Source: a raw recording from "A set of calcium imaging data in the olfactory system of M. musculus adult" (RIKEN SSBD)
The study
In vivo two-photon GCaMP imaging (variant not recorded) in adult mice, at sensory neuron cell bodies, their axon terminals in glomeruli, and mitral/tufted (M/T) cells. The collection compares activity during nasal airflow (natural breathing, artificial sniffing or continuous flow) and odors at several dilutions.

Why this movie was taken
It is one recording of the M/T series in the olfactory bulb (dendrites in glomeruli, inferred), with amyl acetate 1:10000 and continuous airflow instead of sniff pulses; odor, dilution and airflow are inferred from file labels, and the odor itself may be pulsed. Both panels show the same 509 x 24 µm strip, about 0.66 µm per displayed pixel. Top: fluorescence in gray, lightly smoothed. Bottom: dF/F against the 41-46 s mean, 4 µm blur: black no change, red +30%, yellow +80%, white +150% or more, blue -25%, cyan -50%. 188 frames, 0.106 s apart, each the mean of 3 scans, cover 41.0-60.8 s of a 315 s recording. Odor onset near 48 s (first of six presentations) is inferred from other trials, not recorded. There is no breathing trace and no motion or bleaching correction; detector offset is not subtracted. The excerpt was not chosen for its content and may be uneventful.

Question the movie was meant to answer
Does M/T fluorescence change around the inferred odor time under continuous airflow, and if so where, when and in which direction?

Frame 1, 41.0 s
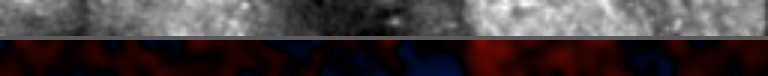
The strip crosses the input layer of the olfactory bulb, where mitral and tufted cells probably send their apical dendritic tufts into glomeruli. Each glomerulus gathers axons from sensory neurons that express the same odorant receptor. Those axons release glutamate onto the tufts, the tufts depolarise, and calcium enters and brightens GCaMP. From other work, periglomerular and short-axon cells hold this excitation in check, so an odor can raise calcium in some glomeruli and lower it in others. Nasal airflow normally packages odor into sniffs and can also drive sensory neurons mechanically. Here steady flow should remove most of that rhythm, testing how M/T cells respond to amyl acetate without sniff pulses.

About 7 s before the inferred odor, the tufts are at rest but not silent. GCaMP-rich neuropil forms a broad, sharply bounded bright territory and a dimmer one, probably separate glomeruli, with a weakly labelled gap between them that holds a few bright puncta, perhaps dendrites or small cell bodies. The bright territory sits modestly above its own 41–46 s mean, most clearly along its border with the gap, while the adjacent gap lies slightly below. This could be spontaneous or flow-driven activity, but a small tissue shift at that steep border could contribute.

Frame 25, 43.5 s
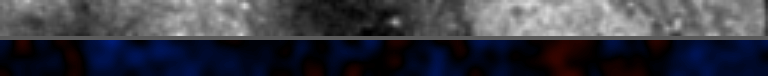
The tufts remain at rest, with small fluctuations in GCaMP signal but no lasting rise or fall, as expected several seconds before the inferred odor. The elevation in the bright territory at 41.0 s is not sustained: the signal is slightly low at 41.4-41.6 s, about 10% up at 42.0 s and about 5% low at 42.7 s. The weakly labelled gap rises on its own, by 10-15% beside the dimmer territory at 41.2 s and again at 43.0 s. The far neuropil, beyond a second cluster of puncta at the distant edge of the bright territory, dips by 5-10% from 41.3 to 42.1 s, rises to about 15% at 42.9 s and is slightly low by 43.5 s.

Each swing fills a whole patch and stops at its border while the neighbours do something else, so detector noise is an unlikely cause. Spontaneous glomerular activity or residual airflow-driven input would fit, with the far patch probably a separate glomerulus. Slight focal movement could contribute, since the swings reverse within about half a second, but a shift of the whole strip should change several territories together. The borders and puncta also hold their places, arguing against a large sideways shift. An odor response would have to outlast or exceed this baseline flicker.

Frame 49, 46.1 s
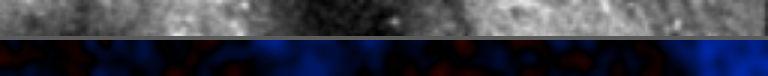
The tufts are still in their resting state, with brief swings in GCaMP signal that now look more like separate glomerular units. The bright territory falls about 10% at 44.9 s and rises about 10% in its near half at 45.2 s, with a spot above 20%, while the far neuropil drops about 10% below its mean after being raised at 44.4-44.8 s. The dimmer territory follows its own course, up at 44.0 s, down at 44.4 s and up again by 5-7% at 45.5-45.8 s, with one edge along a dark seam that may be a glomerular border. The weakly labelled gap has its own rise, about 12% beside the dimmer territory at 45.4 s.

The patches are tens of micrometres wide, change as wholes and do not keep step with their neighbours, which favours separate glomerular activity over a single focal shift, although reversals within 0.2-0.3 s are quick for GCaMP. In other work, external tufted cells burst spontaneously in slices (PMC3166066) and gap junctions couple mitral-cell tufts within a glomerulus (PMC3459005), which could produce such patches. The far patch swings from about 15% above its mean at 45.8 s to about 12% below at 46.1 s, so this is not sustained inhibition.

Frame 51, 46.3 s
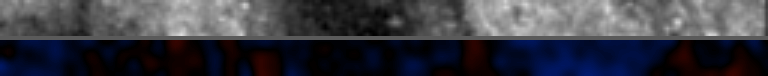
The tufts are still at rest about 1.7 s before the inferred odor, and the far neuropil beyond the puncta recovers from its dip. It was about 12% below its mean at 46.1 s, 8% below at 46.2 s, and by 46.3 s it is near baseline with small raised patches. Sustained inhibition there is therefore unlikely; a brief lull in spontaneous activity that then resumes is possible.

The bright territory moves the other way, from near its mean to about 5% below it across most of its width within 0.2 s, while its border with the gap is slightly raised. A change this small lies within earlier flicker. The two regions have mostly followed separate courses rather than trading signal, so nothing requires a link between them; a slight tissue shift could still account for the raised border. The dimmer territory only flickers, with small rises that change place. Nothing yet looks like a shared, lasting response to steady airflow.

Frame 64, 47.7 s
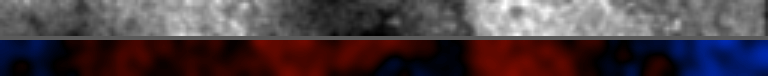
The tufts stay near rest until about 47.6 s, and then, within a single 0.1 s step, calcium signal rises together across several compartments. At 47.7 s the near half of the bright territory and the side of the gap next to the dimmer territory stand about 10% above their means and the dimmer territory about 5%, while the far neuropil, already slipping at 47.5 s, lies about 11% below its mean. The rise is no stronger than earlier flicker but spans more compartments.

This could be the first odor-driven input, with excitation in some glomeruli and lateral inhibition in another, since the 48 s onset is only inferred. It could equally be separate spontaneous swings that happen to coincide, a shared flow-driven one, or a focal shift. The gap has risen by as much on its own before, at 45.4 s, so its brightening need not be signal spreading from its neighbours. The far neuropil has also swung alone in this interval, up about 9% at 46.5 s as oblique, fibre-like streaks stood out, then near baseline by 46.7 s. Only persistence or growth would favour an odor response.

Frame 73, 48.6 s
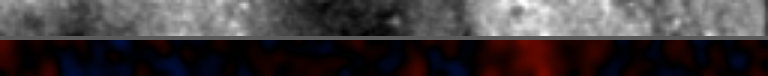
The rise at 47.7 s does not hold, so the tufts show no lasting odor response by about 0.6 s after the inferred onset. The dimmer territory and most of the gap return to around or slightly below baseline by 47.8 s, and the bright territory follows by 48.0-48.2 s. At 48.2-48.3 s most of the strip is a few percent low while the far neuropil has turned slightly positive. By 48.4 s this pattern has largely reversed, and at 48.6 s only the near half of the bright territory stands out, by about 7%, reaching 10-15% in places.

This seesaw weakens the reading of 47.7 s as excitation with lateral inhibition, because swings of a few percent in either direction are ordinary here. Separate glomerular flicker would explain it. The oblique streaks and the dark spot in the bright territory, perhaps an unlabelled soma or vessel, stand out more when the neuropil around them brightens, so their changing contrast does not by itself show tissue moving through focus. Odor may simply not have arrived yet, and the bright territory's new rise must persist to count.

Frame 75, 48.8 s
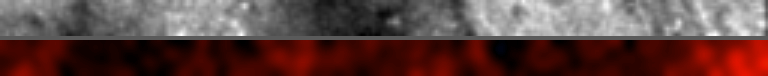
Calcium signal now rises in nearly every compartment at once, the broadest and strongest change so far and the first good candidate for odor-driven input, about 0.8 s after the inferred onset. The rise I was watching in the bright territory had already gone by 48.7 s, so it was flicker. At that moment the gap beside the dimmer territory was raised by about 12% and the dimmer territory was near its mean. Within the next 0.1 s, most of the strip stands about 5-10% above its mean, the part of the dimmer territory beyond the dark seam rises about 9%, and the far neuropil jumps from near baseline to about 20%, approaching 30% at its end.

Sensory axons releasing glutamate together could depolarise tufts in several glomeruli this quickly, with the far glomerulus probably receiving the strongest drive. Movement is not excluded by one frame, but the territories have not previously risen together like this, and the far rise is already larger than any earlier swing. Nothing is clearly suppressed, unlike in the earlier seesaw, but a single frame cannot establish a response.

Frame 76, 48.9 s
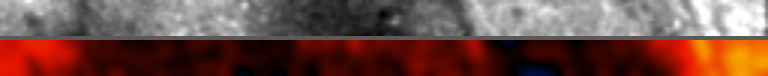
Odor-driven excitation is now the best reading: calcium climbs steeply in two separate patches of tufts, about 0.9 s after the inferred onset. The far neuropil, which moved first, more than doubles its rise within 0.1 s to about 50-60% over its mean. At the opposite end, the part of the dimmer territory beyond the dark seam jumps from about 9% to 25%, and most of the rise stops at that seam. This supports the seam as a glomerular border, with sensory axons of different receptor types probably driving each patch.

Most of the tissue between them stays only 5-10% above baseline, so the broad rise at 48.8 s continues weakly but does not grow as the two patches do. That could be weak drive to other tufts or light spreading from the bright patches. The bright territory's near half slips back, with one small patch just below its mean, too weak to call inhibition. Movement alone now explains little, because the seam and other borders hold their places and the far rise exceeds all earlier flicker. Persistence remains to be shown.

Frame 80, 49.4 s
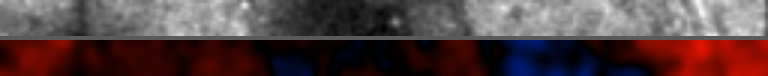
The two excited groups of tufts peak together at 49.0 s and then lose calcium signal quickly, so the response so far is a brief burst rather than a plateau. The far neuropil reaches about 70% above its mean, 80% at its brightest point, and the patch beyond the seam about 33%. By 49.2 s they have eased to nearly 60% and 25%, and by 49.4 s to about 20% and 11%. Their edges stay put throughout, which again fits glomerular borders.

Sensory input has probably dropped, helped perhaps by interneuron feedback: GABA-B inhibition of sensory axon terminals is well established in the main olfactory system (PMC10733964). Residual breathing could still package odor into such bursts despite steady flow. The far signal halves within about 0.1 s at the end, which is quick and needs a fast GCaMP variant or some help from movement.

The dimmer territory stays about 5% raised throughout the burst, a weak elevation that could be modest drive or light spreading from the active patches. The bright territory's small dip has widened but averages under 5%, with patches near 10%. Lateral inhibition is possible, but earlier flicker reached this size.

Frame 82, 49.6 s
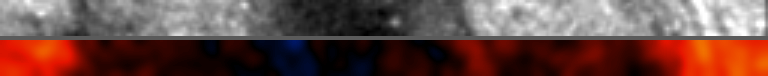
The same two groups of tufts are excited again, so the odor response is a repeated burst rather than a single transient. Beyond the seam, calcium signal climbs from about 11% to 23% at 49.5 s and 32% by 49.6 s, already matching its first peak and again stopping at the seam. The far neuropil regains ground more slowly at first, going from about 20% to 25% and then about 40%, still short of its earlier 70%.

Recurrence in the same places 0.5-0.6 s after the first peak strengthens the case for glomerulus-specific input. Fresh sensory input probably arrives in pulses, from residual breathing despite steady flow or from pulsed odor. The spacing corresponds to slightly under two cycles per second, just slower than the 2-4 Hz breathing of anesthetized rodents (PMC7378796), though this animal's state and breathing are not recorded. Rhythmic bursting by external tufted cells, known from other work, could also contribute. Without a breathing trace these cannot be separated.

The bright territory's dip has vanished and most of it is raised by 5-10%, so lateral inhibition there is not supported. The gap beside the dimmer territory is slightly low, within earlier flicker.

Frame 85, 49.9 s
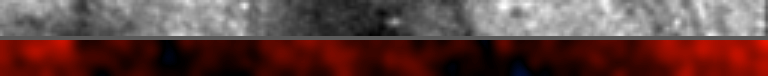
The second burst is over: both groups of excited tufts peak by 49.6-49.7 s and lose calcium signal together, so the response remains pulsed rather than becoming a plateau. The patch beyond the seam slips from about 32% above its mean to 15% by 49.9 s. The far neuropil peaks at about 44%, then falls steadily through 32% to about 19%. Neither has returned to its mean.

The near-simultaneous decline in two widely separated patches suggests that shared sensory drive is ebbing, probably as breathing or odor delivery cycles. Only the far neuropil's second peak was weaker than its first, possibly because of receptor adaptation or feedback inhibition of its axon terminals, though two bursts cannot show a trend.

As they fall, the weakly labelled gap rises to about 10% above its mean within a few frames and its dark core lightens. The gap made similar brief rises before odor, without its neighbours, so this is probably its own flicker, from sparse or out-of-focus tufts, rather than recruitment by the odor. The bright territory's small dip is also within flicker.

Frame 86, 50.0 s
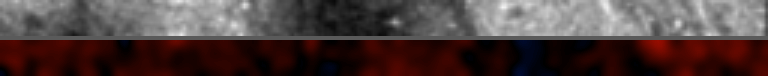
The second burst is almost spent: both groups of excited tufts lose more calcium signal and approach rest, so sensory drive has probably stayed low since the peak. The patch beyond the seam falls from about 15% to 7% above its mean and barely stands out from its neighbour across the seam. The far neuropil falls unevenly. Its outer end drops from about 20% to 8%, while a spot nearer the bright territory still reaches nearly 20%, perhaps tufts that decay later.

More than halving within 0.1 s is fast for GCaMP, so slight movement may exaggerate the decline. However, the sharper oblique streaks are weak evidence for it, because the brightest parts of this patch had saturated the display at the peaks and regain detail as the signal falls. The gap's core darkens again as its brief rise shrinks to 3-4%.

The bright territory shows only a narrow dip of about 5%, well within flicker. A third rise in the same two patches would support rhythmic drive.

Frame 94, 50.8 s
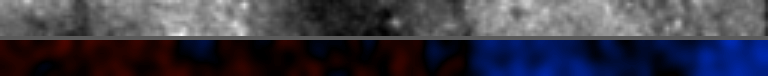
The odor-excited tufts do not fire a third burst: with a peak spacing of 0.5-0.6 s, one was due near 50.1-50.3 s. This weakens a steady rhythm, although odor may simply have ended. The patch beyond the seam settles to flicker around its mean. The far neuropil passes below its mean, averaging about 6% low from 50.1 to 50.8 s and reaching about 14% below at its outer end. Inhibition following excitation is possible, from periglomerular cells or reduced glutamate release. However, the same patch was low for over a second before the response, from 46.7 to 48.0 s, and as deep at 44.2 s, so this dip does not exceed its resting behaviour.

The bright territory makes its own brief excursion, from about 5% below its mean to 8-10% above at 50.3-50.4 s, then 7-9% below at 50.7-50.8 s. This is no larger than its earlier flicker and fills the territory while its neighbours stay near baseline, so spontaneous activity in one glomerulus is a fair reading, though the changes are quick for GCaMP. Its dip must persist to count as suppression.

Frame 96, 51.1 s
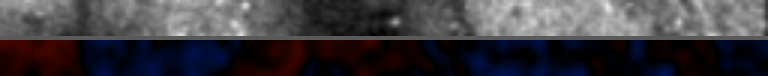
The far tufts climb back to their mean, ending a low spell of almost a second after the bursts. Their outer end goes from about 14% below its mean at 50.8 s to about 6% below at 51.0 s and close to baseline by 51.1 s. Periglomerular feedback may be wearing off or resting activity returning, but a low spell of this length and depth also occurred before the odor response, so the recovery needs no odor-related explanation.

The bright territory's dip also shrinks, from about 8% to 2% below its mean. Having lasted less than half a second, it does not qualify as the suppression I was watching for.

By 51.1 s the patch beyond the seam is about 5% raised while its neighbour across the seam lies about 3% below its mean. Opposite changes meeting at the seam fit two independent glomeruli, but they are small and lie within flicker, so this is not evidence of another burst.

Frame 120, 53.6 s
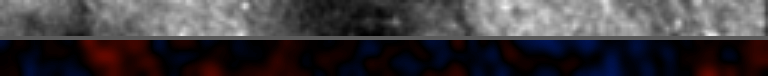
The odor-excited tufts stay out of burst, so the response still consists of the two bursts between 48.8 and 50.0 s. The small rise beyond the seam at 51.1 s was flicker: that patch is near its mean within 0.1 s and rises again only to 6-8% at 53.2-53.3 s.

The far tufts' recovery did not last. After a rise to about 10% at 51.3 s, their outer end stays low, mostly 5-10%, from 51.6 to 53.5 s, reaching about 14% at 52.8 s, and is just above its mean by 53.6 s. Lingering feedback inhibition is possible, but the rise in between argues against one continuous aftermath of the bursts; fluctuating resting activity or slow focal drift would also fit.

The dimmer territory falls by 5-7% at 53.2-53.4 s while the patch across the seam rises, then recovers at 53.6 s with a spot of about 13% beside the seam, again suggesting separate glomeruli. The bright territory rises by 10-12% across its width at 51.6 s, then falls about 9% by 52.5 s. Its dark spot looks sharper at the peak, as an unlabelled object would when the surrounding neuropil brightens, so this could be a spontaneous glomerular event.

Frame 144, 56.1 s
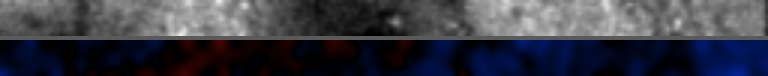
The odor-excited tufts show no new burst, and the far ones sink into another dip that no excitation preceded. Their outer end goes from a few percent above its mean at 53.6-54.0 s to about 10% below at 54.5 s and 14% below at 55.3 s, as deep as the dip after the second burst. It rebounds within 0.1 s, rises 6-9% above its mean at 55.8 s and is about 9% low again by 56.1 s. This makes the dip after the odor bursts less convincing as inhibition they left behind. Fluctuating resting activity in that glomerulus seems at least as likely.

The bright territory swings from about 8% above its mean at 54.0-54.1 s to about 8% below at 54.4 s and again at 54.9 s, is slightly up at 55.7 s and about 5% low at 56.1 s. Its rebound argues against bleaching across the whole strip. The spot beside the seam is gone by 54.0 s and the area is 5-10% low at 55.3 s, but at 55.6 s it brightens again, to about 20% at one place, without the patch across the seam. Such separate courses favour local spontaneous activity, although slight movement cannot be excluded.

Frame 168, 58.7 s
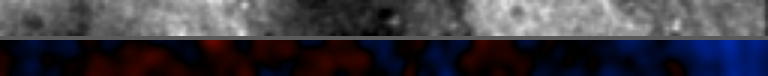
The two odor-excited groups of tufts still fire no new burst, about 6 to 9 s after the last one ended. The far tufts' outer end stays mostly low, reaching about 15% below its mean at 56.9 s and about 11% below at 58.7 s. It is at its mean at 57.3-57.4 s, however, so this is fluctuating resting activity or focal drift rather than steady inhibition.

Between 56.6 and 57.0 s the dimmer and bright territories go from slightly raised to about 5% low while the gap between them rises by a similar amount. A focal shift spreading neuropil signal into the gap could do this, but at 57.3 s the gap and the bright territory are both about 8% low, so they do not simply exchange signal. Independent flicker explains both moments better.

At 57.8-57.9 s the bright territory brightens by about 7%, up to 15% in places, stopping at its far border, and is near its mean by 58.3 s. That confinement suits a small spontaneous event in one glomerulus. Its dark spot stands out more with the rise, as expected when only the surrounding neuropil brightens.

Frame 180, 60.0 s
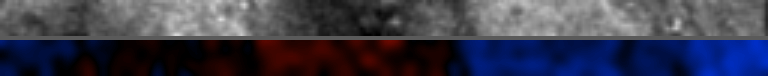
The two odor-excited groups of tufts remain out of burst, and the larger swings are now in the bright territory, which did not join the odor response. Its near half is raised by 5-10% from 59.1 to 59.6 s, with spots above 15%, mostly within its borders. It returns near its mean at 59.7 s, then falls about 10% below it almost uniformly by 60.0 s. The far tufts briefly rise 5-10% at 59.5 s, then drop to about 17% below at their outer end, slightly deeper than before.

Loss of resting activity or inhibition could lower both regions. Because the bright territory, the puncta beyond it and the far neuropil fall together while the gap rises about 6%, this moment could also be a focal shift, more plausibly than earlier swings that stayed within one territory. The bright territory's dip is no deeper than its resting dip at 44.9 s, so it is weak evidence for suppression. A spontaneous glomerular event may explain the preceding rise. The patch beyond the seam stays slightly low.

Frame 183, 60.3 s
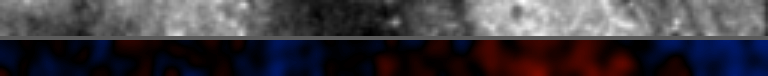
The bright territory's tufts regain their signal within about 0.2 s, so their dip at 60.0 s was too brief to count as suppression. Their near half goes from about 10% below its mean to 7% below one frame later, then about 5% above at 60.2 s and 6% above by 60.3 s, with spots near 12%, mostly within their own borders. Refocusing may contribute, because the gap loses its rise as the neuropil brightens, and so rapid a reversal is quick for GCaMP. A small spontaneous glomerular event would also fit; the sharper dark spot cannot decide, since it stands out whenever its surroundings brighten.

The far tufts do not follow at once. They stay about 15% low at their outer end through 60.2 s and only partly recover, to about 7% low, by 60.3 s. Either their resting activity fluctuates separately or the tissue shifts unevenly along the strip. The patch beyond the seam is a few percent below its mean, so neither odor-excited group has resumed bursting.

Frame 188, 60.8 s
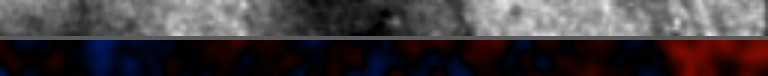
The far tufts burst again, about 12 s after the inferred odor onset and without the partner patch beyond the seam. Their calcium signal climbs from about 7% below its mean to baseline at 60.4 s, then to about 20% above at 60.5-60.6 s, with spots above 25%. It falls to about 10% at 60.7 s and is still there at 60.8 s. This is their largest rise since the two odor bursts, but less than a third of the first and only slightly above the pre-odor swing of about 15% at 45.8 s.

The rise stops at an oblique border with the bright territory, which meanwhile slips from raised to slightly low and back near its mean. Such confinement suits one glomerulus that is active spontaneously, perhaps through its external tufted cells bursting. The oblique streaks sharpen at onset, so a slight shift could add to it, but they stay visible as the signal halves.

A rise in this glomerulus is therefore not proof of odor by itself. The paired, larger bursts at 48.8-50.0 s remain the best candidate for an odor response, but one presentation with an inferred onset cannot confirm it, and no lasting suppression is established.

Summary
Mitral and tufted cells receive glutamate from odorant-receptor-specific sensory axons in glomeruli, and local interneurons restrain that drive; GCaMP reports the resulting calcium. From 41.0 to 48.7 s the tufts rested, with swings mostly of 5-10%, up to about 15%, that filled whole territories and ran largely independently of their neighbours. This fits separate glomerular activity, spontaneous or flow-driven, better than one shared focal movement, though the swings are quick for GCaMP. At 48.8-48.9 s two widely separated patches, the far neuropil and the part of the dimmer territory beyond the dark seam, became excited together. They peaked at 49.0 s (about 70% and 33% above their means), fell to about 20% and 11% by 49.4 s, peaked again at 49.6-49.7 s (about 45% and 32%) and were nearly back at rest by 50.0 s. The bright territory between them showed no comparable burst, although most of the strip stayed about 3-6% raised, from weak drive or spreading light. Pulsed sensory drive is the likeliest cause, from residual breathing or odor delivery. Afterwards the far tufts dipped repeatedly, by up to 14-17% at their outer end, much as they had before odor, and the bright territory swung both ways by about 10%. At 60.5-60.6 s the far tufts rose alone, to about 20%, and were still raised by about 10% at 60.8 s.

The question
The movie answers partly. M/T fluorescence does change near the inferred odor time: it rises in two patches, in two bursts between 48.8 and 50.0 s, beginning about 0.8 s after the inferred onset. The frames at 48.9-49.2 and 49.5-49.7 s show this best; at 49.9 s both patches are still raised while fading. Their size, pairing and fixed borders exceed baseline flicker: the patch beyond the seam never passes 8% outside the bursts, and the two patches are uncorrelated at rest but rise and fall together here. Lasting suppression is not established, because later dips fluctuate and resemble those before odor. Odor causation is unproven: onset is inferred, only one presentation is covered, and the far patch also rises at 60.5 s. Without a pulsed-sniff comparison, the role of continuous airflow remains unknown.

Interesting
1. The response came as two bursts 0.5-0.6 s apart, without a third. Residual breathing or pulsed odor could package the input, or external tufted cells could burst intrinsically. The rate, slightly under two per second, is just slower than the 2-4 Hz breathing of anesthetized rodents (PMC7378796), but breathing here is unknown. The two bursts are fairly certain, their cause is not. Record respiration and odor concentration, then compare all six presentations; blocking glutamate receptors in the bulb would test dependence on synaptic excitation.

2. The far tufts peaked lower the second time (about 45% against 70%), while the patch beyond the seam matched its first peak (32% and 33%). Glomeruli may differ in receptor adaptation or presynaptic inhibition. Confidence is low with one pair of bursts. Image sensory terminals alongside the tufts, and block GABA-B receptors.

3. At rest each territory, including the weakly labelled gap, flickered largely on its own, and the far tufts rose alone at 60.5-60.6 s. This could be spontaneous activity within single glomeruli. It need not come from the nose: in anesthetized rats, blocking the olfactory nerve left spontaneous bulb firing unchanged (PMC3166066). Confidence is moderate, because the swings reverse quickly and movement was not corrected. Repeat without odor, with a calcium-insensitive red marker to correct for movement, and with nasal airflow stopped.

